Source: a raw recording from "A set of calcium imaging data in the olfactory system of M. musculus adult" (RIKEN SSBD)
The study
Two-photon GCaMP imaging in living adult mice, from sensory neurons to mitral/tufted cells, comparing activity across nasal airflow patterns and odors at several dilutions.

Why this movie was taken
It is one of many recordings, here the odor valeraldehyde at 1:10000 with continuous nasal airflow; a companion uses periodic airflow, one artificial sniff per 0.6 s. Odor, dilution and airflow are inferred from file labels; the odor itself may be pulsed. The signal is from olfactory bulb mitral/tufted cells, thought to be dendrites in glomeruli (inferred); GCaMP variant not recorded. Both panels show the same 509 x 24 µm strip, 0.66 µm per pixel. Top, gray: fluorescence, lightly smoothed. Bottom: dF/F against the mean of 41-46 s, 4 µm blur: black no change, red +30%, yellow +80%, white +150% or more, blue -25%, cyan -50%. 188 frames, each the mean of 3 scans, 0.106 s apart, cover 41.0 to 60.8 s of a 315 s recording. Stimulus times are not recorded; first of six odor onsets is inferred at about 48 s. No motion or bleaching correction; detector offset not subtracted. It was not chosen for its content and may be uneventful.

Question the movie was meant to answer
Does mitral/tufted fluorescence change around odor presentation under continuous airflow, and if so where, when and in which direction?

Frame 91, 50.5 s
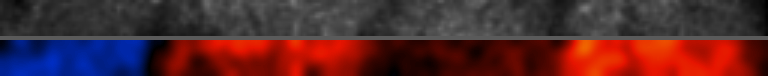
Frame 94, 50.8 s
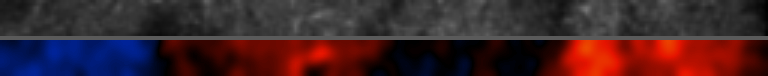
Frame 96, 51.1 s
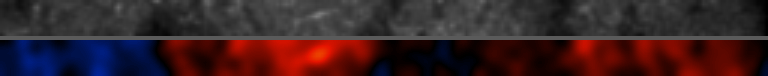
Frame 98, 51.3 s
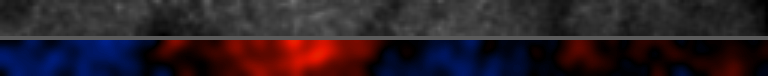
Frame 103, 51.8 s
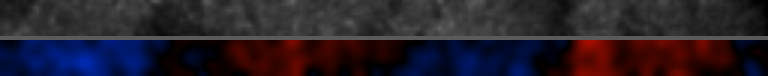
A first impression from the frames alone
One glomerulus-sized group is excited by the odor and then falls below baseline while its neighbours are still raised. Seen: this group reaches about 90% above its mean, is only weakly raised at 50.0 s and about 15% low at 50.3-50.5 s. That is about twice its pre-odor dips. The low zone ends at an anatomical border, and the adjacent tissue is still above baseline. The group is low again at 53.4-54.2 s. Established: a drop below baseline needs ongoing activity to be silenced. Inference: periglomerular or granule-cell inhibition, perhaps lateral inhibition from the strongly driven neighbours. Potassium currents or loss of tonic airflow-driven input could do the same. A weakly excited group that is suppressed after odor would sharpen contrast between glomeruli.

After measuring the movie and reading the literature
One glomerulus dips below rest after odor
After a brief odor pulse, one patch of output-neuron signal in the mouse smell center dropped below its resting level for about half a second while its neighbours were still active, and it did so again in a second recording of the same place.

What could not be tested comes first. There are no blank trials, no further odor presentations, no airflow or axial-movement record and no inhibitor or sensory-axon data. The claim therefore covers one glomerulus-sized group in one strip, in two of two presentations, and its cause is untested.

Mitral and tufted cell dendrites gather in glomeruli, each fed by one receptor type. The odor excites every group in this strip, but the leftmost ends differently. Its two bursts peak at frames 78 and 83. It then collapses within about 0.4 s, passes below rest at frame 87 and stays at -27 to -30% in frames 89-92, or about -15% in the colour panel. The second group is then still at +82% and the right-hand regions above +110%, though the third is only at +13%.

Noise does not explain it: the worst comparable pre-odor dip is -11%, and ten of ten sub-blocks fall below their own earlier minima. Shared drift is about -0.7% per second, and the group does not move sideways. Frame averaging, smoothing and the choice of baseline cannot make a trough this deep in one group. The first reader's second low spell, at 53.4-54.2 s, is not separable from drift.

The companion under periodic airflow repeats it. Over three whole sniff cycles the group is 17.5% low after drift correction, against a worst baseline value of -4.2%; in the main movie the same window gives -13.0% against -2.1%. Two results weaken exclusivity. The third group also dips slightly and later in both movies, and in the companion single frames fall only moderately below ordinary sniff troughs (-50% against -37%).

On cause, sniff-locked modulation in this group falls to 0.77 of its earlier size. That lies within the range of other groups (0.72 to 0.87), though the right-hand groups lose less and the gap gains. A selective, complete loss of airflow-driven input is unlikely; a partial loss is not excluded. No gradient points to the active neighbour, so lateral inhibition is possible but unsupported over intraglomerular inhibition, reduced glutamate drive or after-hyperpolarization.

Biphasic glomeruli are known. PMC8059884, the nearest paper opened, reports them in 3.5% of pairs for glutamate and ties M/T suppression mostly to reduced drive. PMC11908152 shows excited and suppressed glomeruli side by side, and PMC13116878 a basal activity that could be lowered. What remains is one example under two airflow regimes. The source paper could not be read. I conclude that the undershoot is real here, its mechanism cannot be told, and it is a modest case of known behaviour.

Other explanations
1. Reduced excitatory drive (OSN adaptation or after-suppression, or less external tufted drive). For: sniff-locked modulation falls 23% in this group, and PMC8059884 finds M/T suppression often accompanied by lowered glutamate. Against: the second and third groups lose as much modulation without a deep undershoot. Not against: right-hand groups lose less. About 35%.

2. After-hyperpolarization or potassium currents. For: it follows strong bursts, and the dip between bursts is deep here (38% against 168%). Against: more strongly driven groups (peaks above 400%) show no early undershoot, though slow decay could mask one. About 15%.

3. Lateral inhibition from strong neighbours. For: timing. Against: no gradient towards the active neighbour; the third group, flanked by active groups, goes only weakly negative, and later. Scattered light from the neighbour could hide a gradient. About 20%, counted inside circuit inhibition.

4. Bleaching or slow drift: measured, present in all groups, explains the late blue but not the trough. Below 3%.

5. Axial movement or blood-flow absorption: not testable from one plane. Against: neighbours rise as this group falls, it stops at the border, and it repeats. About 5%.

6. Detector offset: rescales dF/F, cannot make it negative. Rejected.

7. Airflow change at odor valve switching: no airflow trace, not testable. Five of six regions lose modulation, so a shared contribution is open. About 7%.

8. Chance lull: unlikely in 2 of 2 presentations at the same time, but n is 2 with no blank. About 2%.

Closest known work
Nearest, PMC8059884 (passages read): glutamate and calcium imaging of M/T dendrites. Same: biphasic excitation plus suppression in single glomeruli (3.5% of glomerulus-odor pairs, glutamate signal), and suppression below baseline. Differs: several-second odors, repeated inhalations, suppression scored up to 0.5 s after offset; it links most M/T suppression to lowered glutamate. Left as new here: only that one such excite-then-dip response occurs under continuous as well as periodic airflow in the same glomerulus, at about 0.1 s resolution.

PMC11908152 (passages read): GCaMP6f in M/T glomeruli of awake mice. Same: excited and suppressed glomeruli side by side, suppression correlated with excitation, modelled with inter- and intraglomerular inhibition. Differs: sorted by concentration response, not by an undershoot after excitation.

PMC13116878 (passages read): stable, partly airflow-driven basal glomerular activity; supports a level that can be lowered. Differs: mixed labelling, no post-odor undershoot in the passages read.

PMC3610170 (opened and searched for suppression terms): nothing relevant returned.

PMC6367436, PMC7335155, PMC5179112, PMC4801895, PMC8127944: titles and abstracts only, not opened.

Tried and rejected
- My first statement that glomeruli without a deep undershoot lose as much sniff modulation was too broad: true for the second and third groups, false for the right-hand groups and gap. Corrected.
- Full-strip registration failed in a few frame groups (about 200 px); only the group and its border were used.
- A separate second low phase in main: not separable from shared drift.
- A gradient pointing at the active neighbour: none seen.
- Incomplete silencing: image correlation with baseline falls at the trough (0.92 in main, 0.89 in the companion, against 0.96-0.98 elsewhere). Scattered light or lower signal could do this; no conclusion drawn.
- dF/F colours are clipped and blurred; used only as a check.
- Processing: three-scan averaging and light smoothing blur time by about 0.1 s and space by a few um, and cannot produce a half-second negative swing in one group. F0 from 41-46 s plus drift shifts zero by several percent, less than the trough. The excerpt holds one presentation per movie, so trial variability is untested.

